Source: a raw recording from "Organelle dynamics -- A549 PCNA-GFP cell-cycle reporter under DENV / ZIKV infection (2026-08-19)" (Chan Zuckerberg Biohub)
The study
Live A549 human lung adenocarcinoma cells, endogenously tagged with PCNA-GFP, were left uninfected or given dengue or Zika virus at MOI 5 (70,000 cells seeded per well) and imaged in 3D on the mantis label-free and light-sheet microscope. The collection has 25 fields per condition, one well each, to follow the cell-cycle reporter and cell structure under infection.

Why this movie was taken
It is one of 25 fields of the dengue well, not chosen for what it shows, so it may be uneventful. Left panel: PCNA fluorescence (white), which reports DNA replication foci in S phase. Right panel: label-free phase of the same field, one plane. No channel reports which cells are infected. There are 67 frames, 30 min apart, from 5 h to 38 h after infection; virus was added before filming. Scale 0.227 µm per pixel. Fluorescence is a projection that may not span the cells' whole depth, shown with gamma 0.55 and fixed contrast; the brightest parts can saturate. Bleaching, drift and focus are uncorrected. Fields of one well can overlap, so they are not independent replicates.

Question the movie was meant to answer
How, if at all, do the PCNA signal, cell-cycle behaviour and appearance of cells change over time in a dengue-exposed culture?

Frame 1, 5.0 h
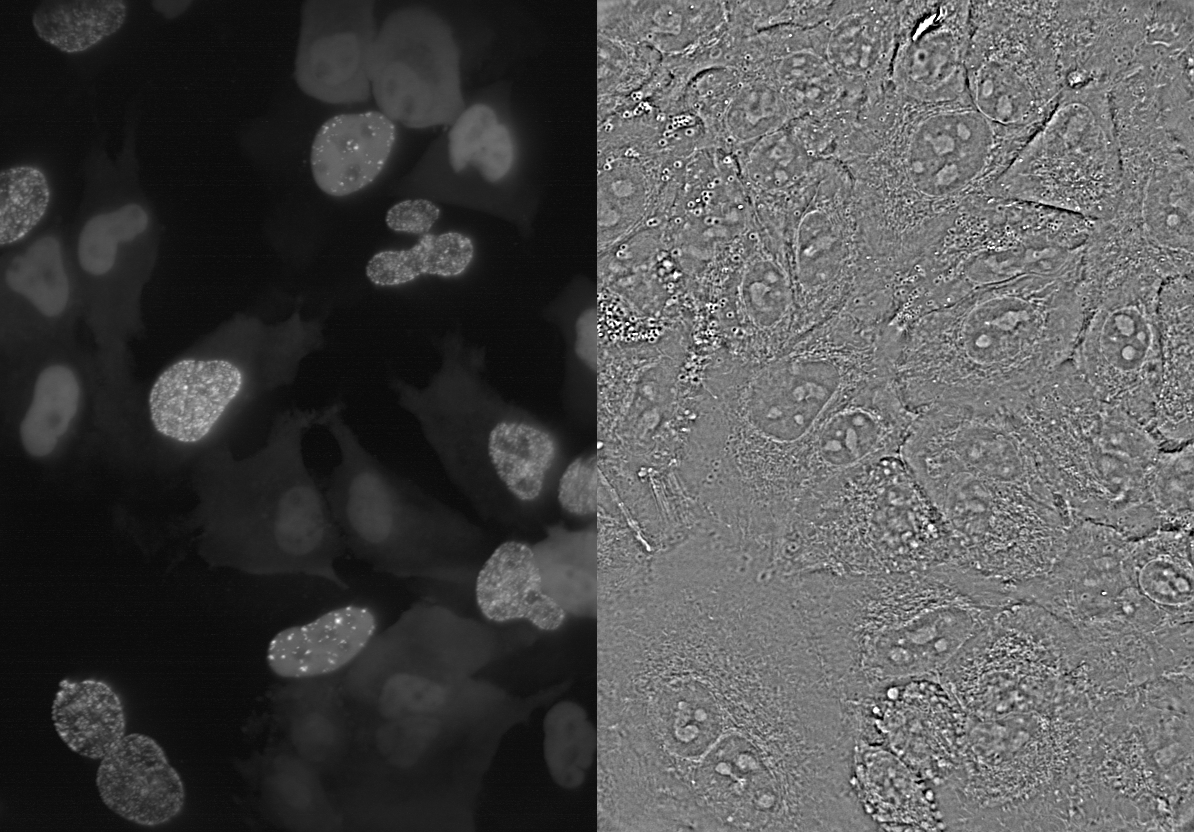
These are A549 lung carcinoma cells carrying GFP on their own PCNA, the ring-shaped clamp that holds DNA polymerase on its template. Clamps concentrate where DNA is being copied, so in cycling cells an S-phase nucleus is speckled. Many fine foci mark early to mid S, fewer and larger ones mark late-replicating heterochromatin, and an even nuclear signal fits G1 or G2. Dengue copies its RNA in the cytoplasm on remodelled ER, so any effect on replication or division would be indirect. The experiment asks whether one emerges over the next 33 h.

At 5 h the culture is asynchronous and actively replicating. Roughly half of the clearly labelled nuclei are finely speckled, and two hold a few large foci, as in late S. Two central neighbours have dim, even nuclei barely above their cytoplasm, probably G1 or resting. Two adjacent cells at the top carry PCNA throughout the cell around intact nuclei. Lobed nuclei and a touching, similarly speckled pair, possibly one binucleate cell, show pre-existing irregularity. In phase, most cells are spread, with distinct nucleoli; some are packed with granules or vesicles, and many carry no detectable PCNA-GFP. Uninfected fields at 5 h also hold speckled, even, irregular and cell-wide patterns, so none of this is assignable to dengue.

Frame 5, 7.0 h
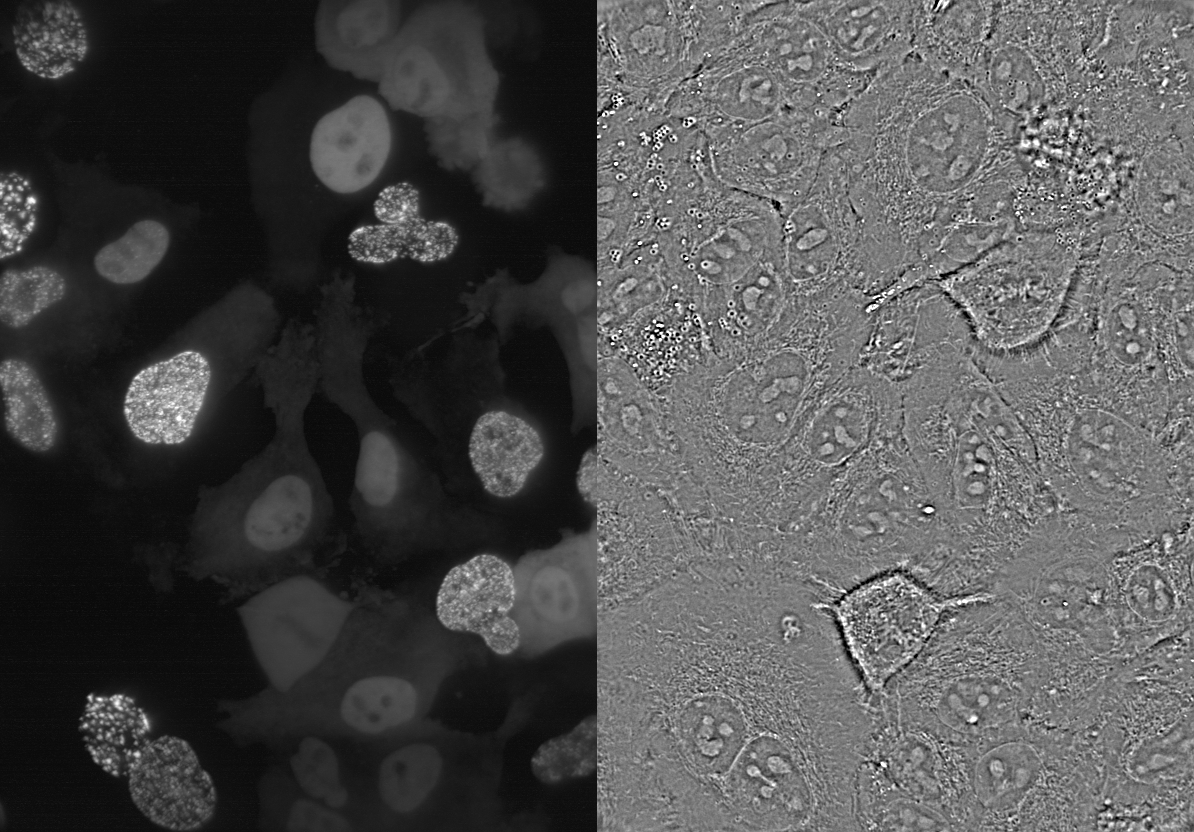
The culture keeps cycling: cells enter S, leave S and divide, with no visible block. Both late-S nuclei lose their last large foci between about 6 and 6.5 h and become even, as expected when clamps come off finished DNA. The lower of these cells then retracts onto thin fibres at 7 h with PCNA spread cell-wide, probably nuclear envelope breakdown at mitotic entry after a strikingly short visible G2 of an hour or less. A cell with an even, lobed nucleus rounds at 5.5 h and splits by 6 h; its daughters then look blebbed. Another cell, lacking detectable PCNA-GFP, also retracts.

Two even nuclei at the left edge gain foci by 7 h, marking S entry. The dim central pair brightens in the nucleus without foci, probably accumulating PCNA in G1, while extending processes. In the touching pair, one nucleus turns coarse while the other stays fine, so their replication is out of step. Phase shows no separate border around either nucleus, so they could still share one cytoplasm, though shared cytoplasm often synchronises nuclei. None of this points to a dengue effect.

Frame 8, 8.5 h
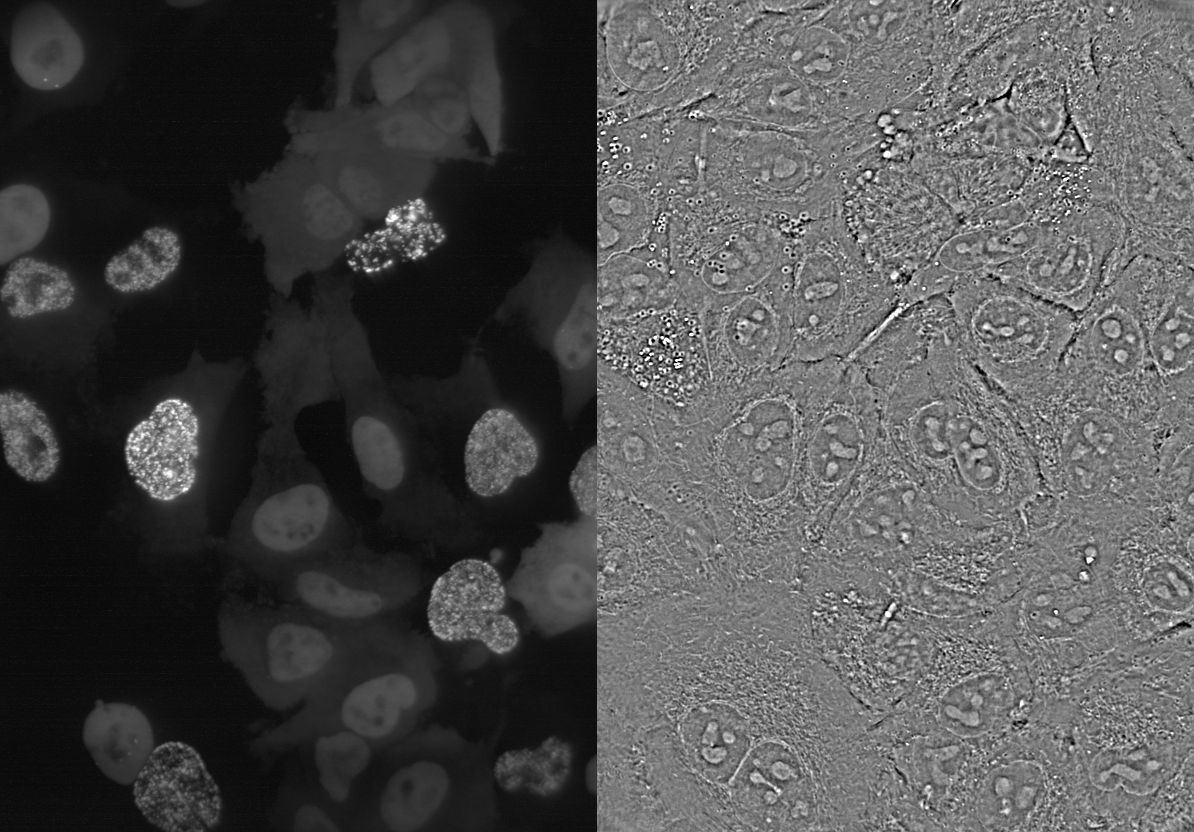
The culture pushes cells through mitosis, S-phase exit and S-phase entry side by side, with no sign of arrest. The lower retracted cell has split by 7.5 h, confirming mitosis; by 8 h its daughters are flattening and have re-formed nuclei that draw PCNA back in. The large even nucleus near the top, probably the other former late-S cell, loses its boundary by 7.5 h as PCNA floods the cell. By 8.5 h two dim nuclei lie close together there, probably its daughters, though one divided nucleus is possible. If so, its G2 was also short, about 1 to 1.5 h. The unlabelled retracted cell divides too.

Three nuclei lose their coarse foci over 1 to 1.5 h, as finished replicons release their clamps. One belongs to the touching pair; its partner is still speckled, so if these two nuclei share a cytoplasm, each runs its own replication programme. A left-hand nucleus, even at 7 h, is speckled by 7.5 h, so S-phase origins fire within one frame interval.

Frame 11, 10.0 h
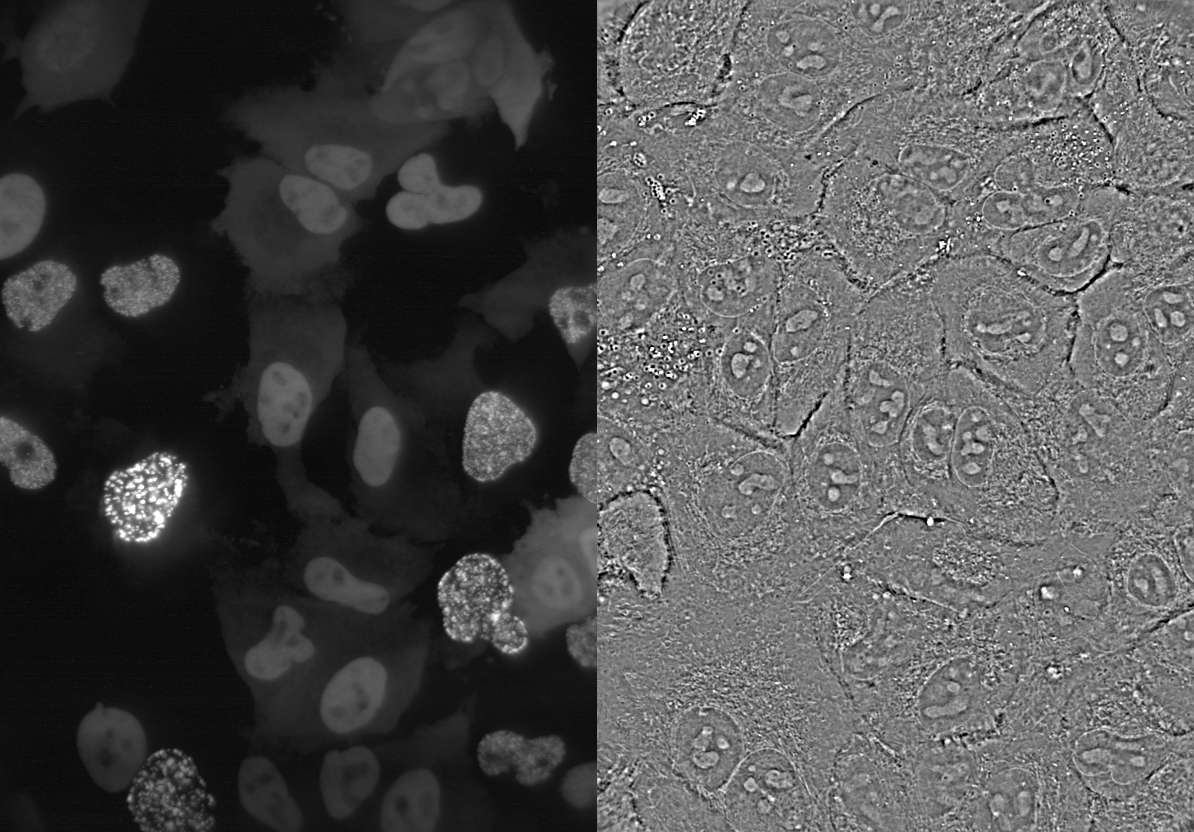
The culture keeps moving through the cycle, and one interphase cell moves its whole nucleus. The lobed nucleus near the top finishes S phase: its coarse foci thin out by 9 h, leaving only tiny dots at 9.5 h and none at 10 h, as the last clamps unload. The brightest nucleus on the left and the lobed one on the right grow coarser, moving toward later replication, while a right-edge nucleus gains foci by 9 h, marking S entry.

The upper-left cell loses its nuclear PCNA to the cytoplasm between 9.5 and 10 h while its margins retract, probably entering mitosis. The suspected daughters at the top now have two distinct, brighter nuclei, which favours division over one split nucleus.

In the central cell, the nucleus squeezes through a narrow neck into the broad advancing sheet, roughly 25 µm in an hour, probably driven by actomyosin. It recovers its oval shape and keeps its PCNA, arguing against gross envelope rupture. Nothing here is attributable to dengue.

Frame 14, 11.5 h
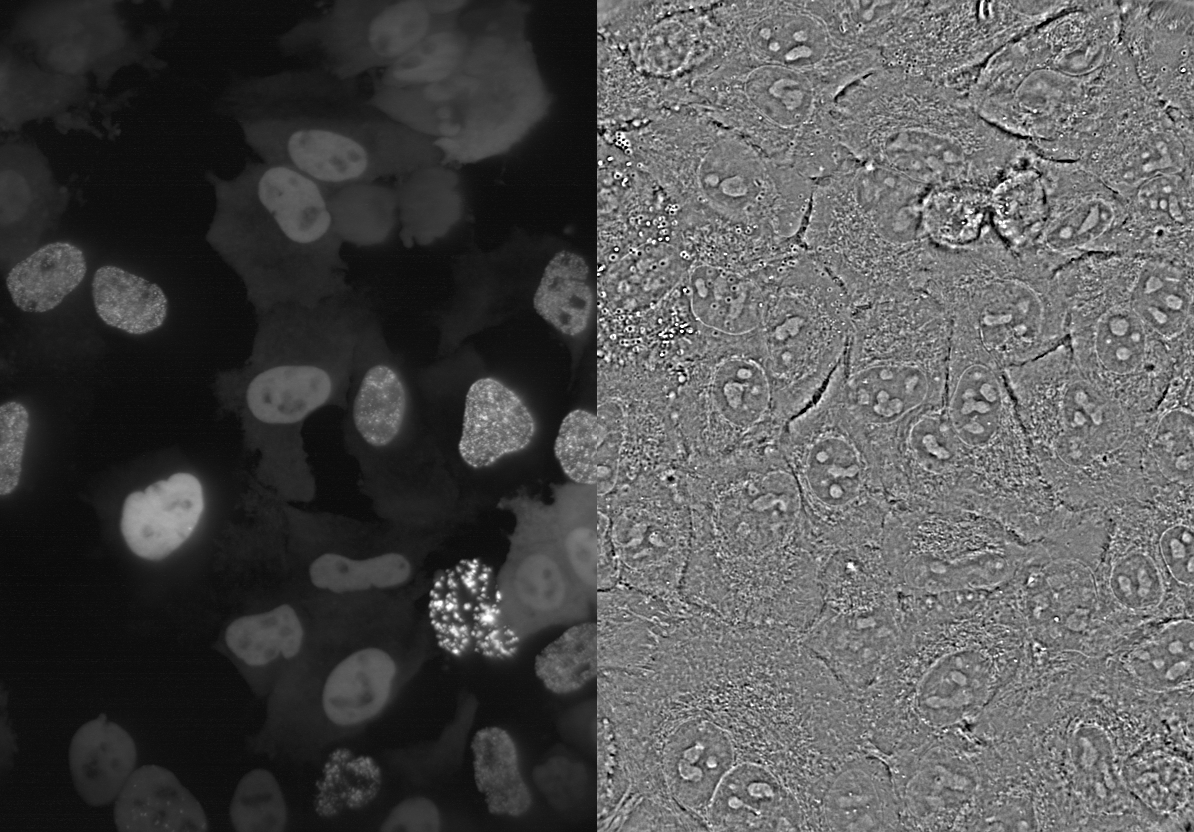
The culture continues to complete whole cell-cycle steps. The brightest left-hand nucleus leaves S phase: its coarse foci become fewer and blobbier by 10.5 h, collapse to a few dots by 11 h and are almost gone at 11.5 h. Its nucleoplasm is now bright and even, as expected if unloaded PCNA stays in the nucleus rather than being destroyed. The bottom-left nucleus also loses most foci, while the right-hand lobed one coarsens toward late S.

The lobed nucleus near the top disperses its PCNA by 11 h, and the cell has split into two rounded daughters by 11.5 h, so lobing did not prevent division; its G2 was again only about 1 h. A left-edge cell also loses its nuclear boundary at 10.5 h.

A central even nucleus becomes speckled only at 11.5 h, supporting the earlier G1 reading. One lower nucleus goes from even at 10.5 h to clumped foci at 11 h; nuclei in uninfected fields also start S phase with clumped PCNA, so this is not a sign of infection. No dengue effect is evident.

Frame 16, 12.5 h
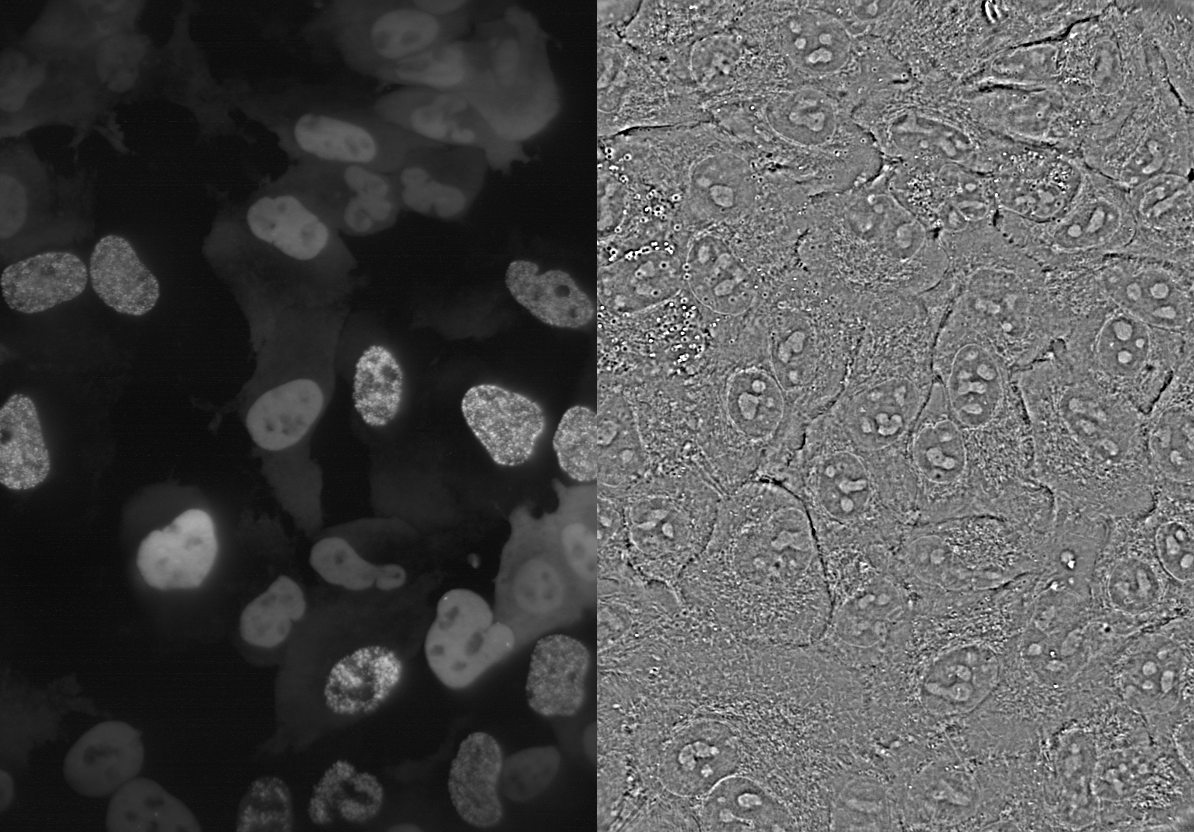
Cells start and finish DNA copying within this hour. The right-hand lobed nucleus ends S phase: its many large foci fall to a scatter of small dots in a bright, even nucleoplasm by 12 h, and nearly all are gone at 12.5 h. The last late replicons therefore probably finish almost together, and their clamps come off.

S entry is just as quick. The lower central nucleus is even at 11.5 h, speckled by 12 h and clumped at 12.5 h, and the central oval one also turns patchy within an hour of its first speckles. A bottom nucleus gains foci too. Clumping is thus a common early-S stage here, as it is in uninfected fields.

The new daughters at the top flatten and pull PCNA into irregular nuclei. A dumbbell-shaped nucleus, one of the daughters born at about 7.5 h, narrows to a neck, probably under cytoskeletal force, yet keeps its PCNA. Nothing marks a dengue effect.

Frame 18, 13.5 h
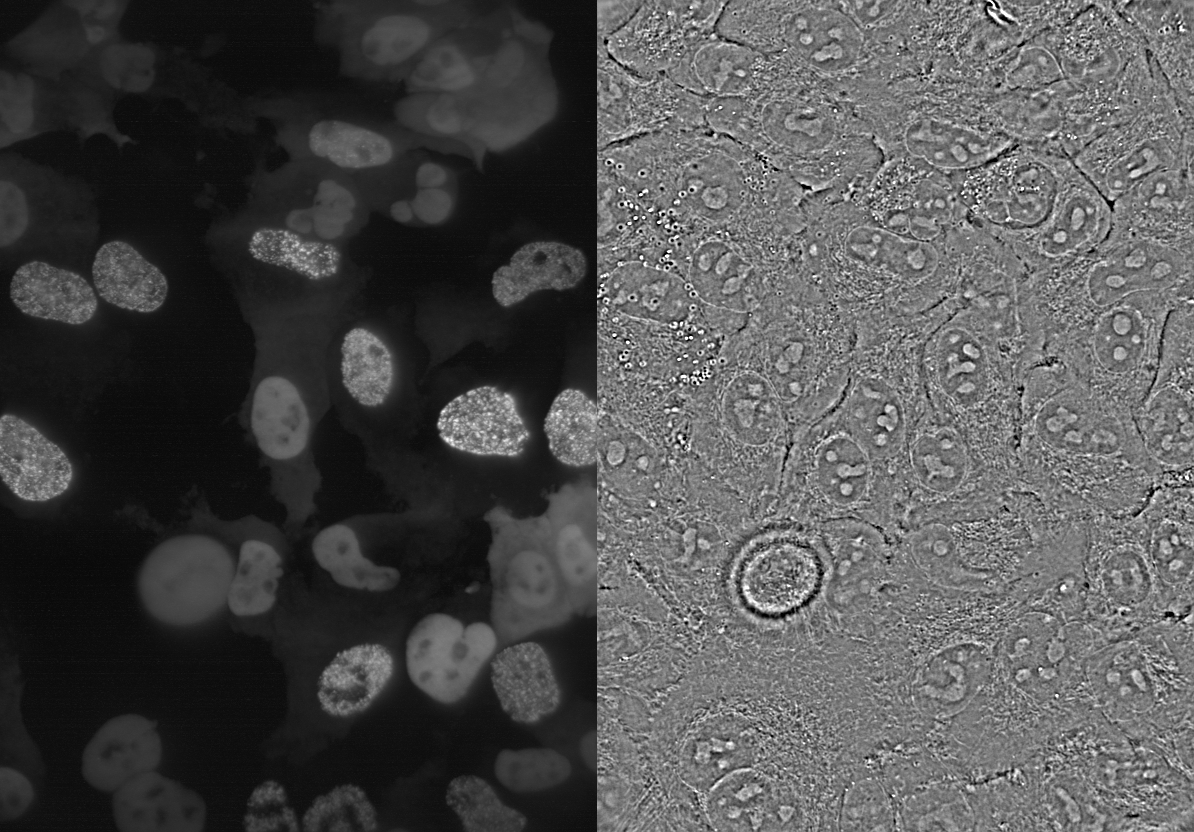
The brightest left-hand cell, which finished S phase at about 11.5 h, now enters mitosis. By 13 h its nucleus turns mottled and loses the dark holes left by nucleoli, as in prophase, when chromatin condenses and nucleoli disassemble. By 13.5 h its envelope has probably broken down: PCNA dims as it spreads through a smooth ball of cytoplasm, and phase shows the flat cell fully rounded. Its G2 lasted about 1.5 to 2 h, so this cell passed from replication to mitosis without arrest.

The upper central nucleus is even at 12.5 h, faintly speckled at 13 h and full of bright foci at 13.5 h, and the oval nucleus above it also gains foci. In the central oval cell, patchy foci spread more evenly, supporting clumping as an early-S stage. The right-hand lobed nucleus loses its last dots, so it is now probably in G2.

The upper daughters' nuclei resolve into clusters of rounded lobes, perhaps because envelopes re-formed around poorly gathered chromosomes. Their mother was already lobed, so dengue need not be involved.

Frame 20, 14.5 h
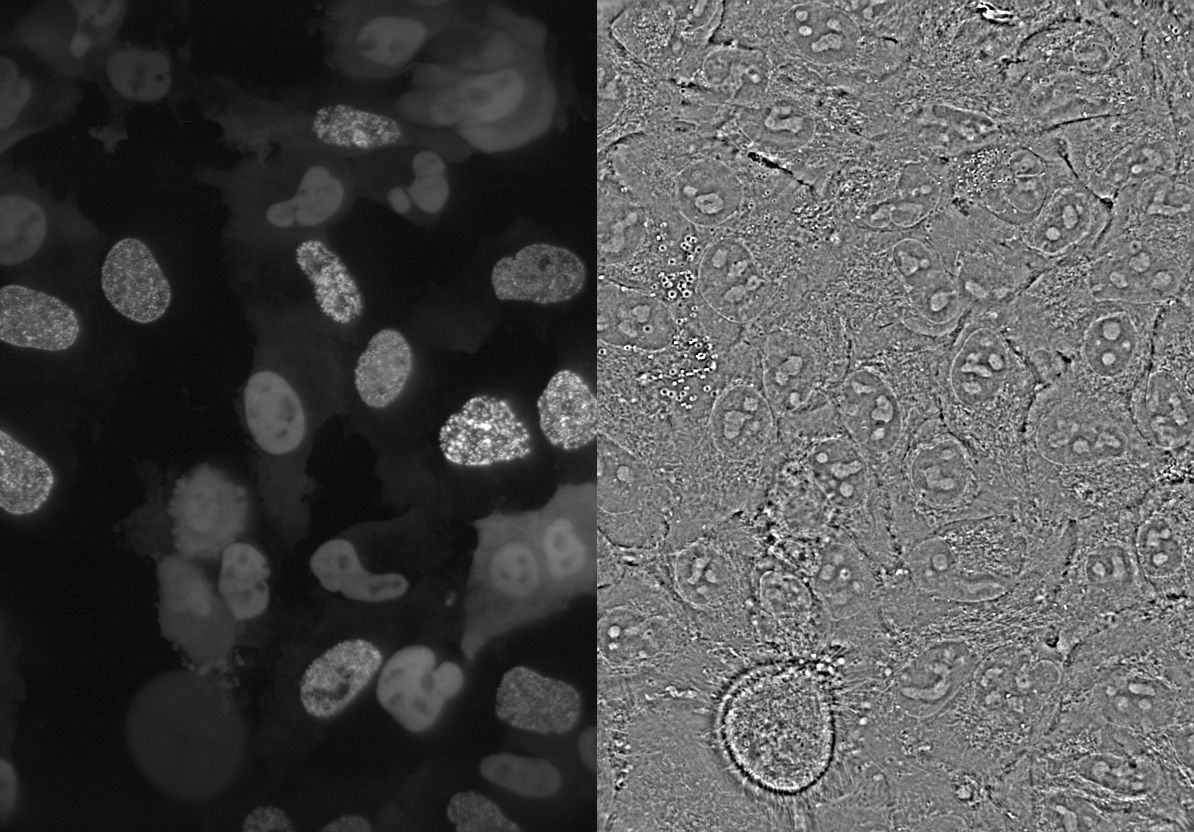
The bright left-hand cell completes mitosis, and a second, larger cell enters it. The first has split into two blebbing daughters by 14 h, within about half an hour of full rounding. By 14.5 h the lower daughter is spreading while the upper still blebs. PCNA is concentrating in a faint nucleus in each, so the re-formed envelopes are probably importing it again.

At lower left, the touching pair, both even and rounded at 14 h, vanishes by 14.5 h. One large ball with dim, dispersed PCNA replaces the two nuclei, and phase shows one rounded cell, bigger than the previous mitotic one. The simplest reading is a binucleate cell whose envelopes broke down together, since mitotic kinases act through shared cytoplasm. Its nuclei had left S phase about 3 h apart, so they entered mitosis together despite replicating out of step. The number of daughters will test this.

Elsewhere, the bright speckled nucleus at right coarsens as replication moves to later domains, while the heart-shaped nucleus stays even, probably in G2. None of this indicates a dengue effect.

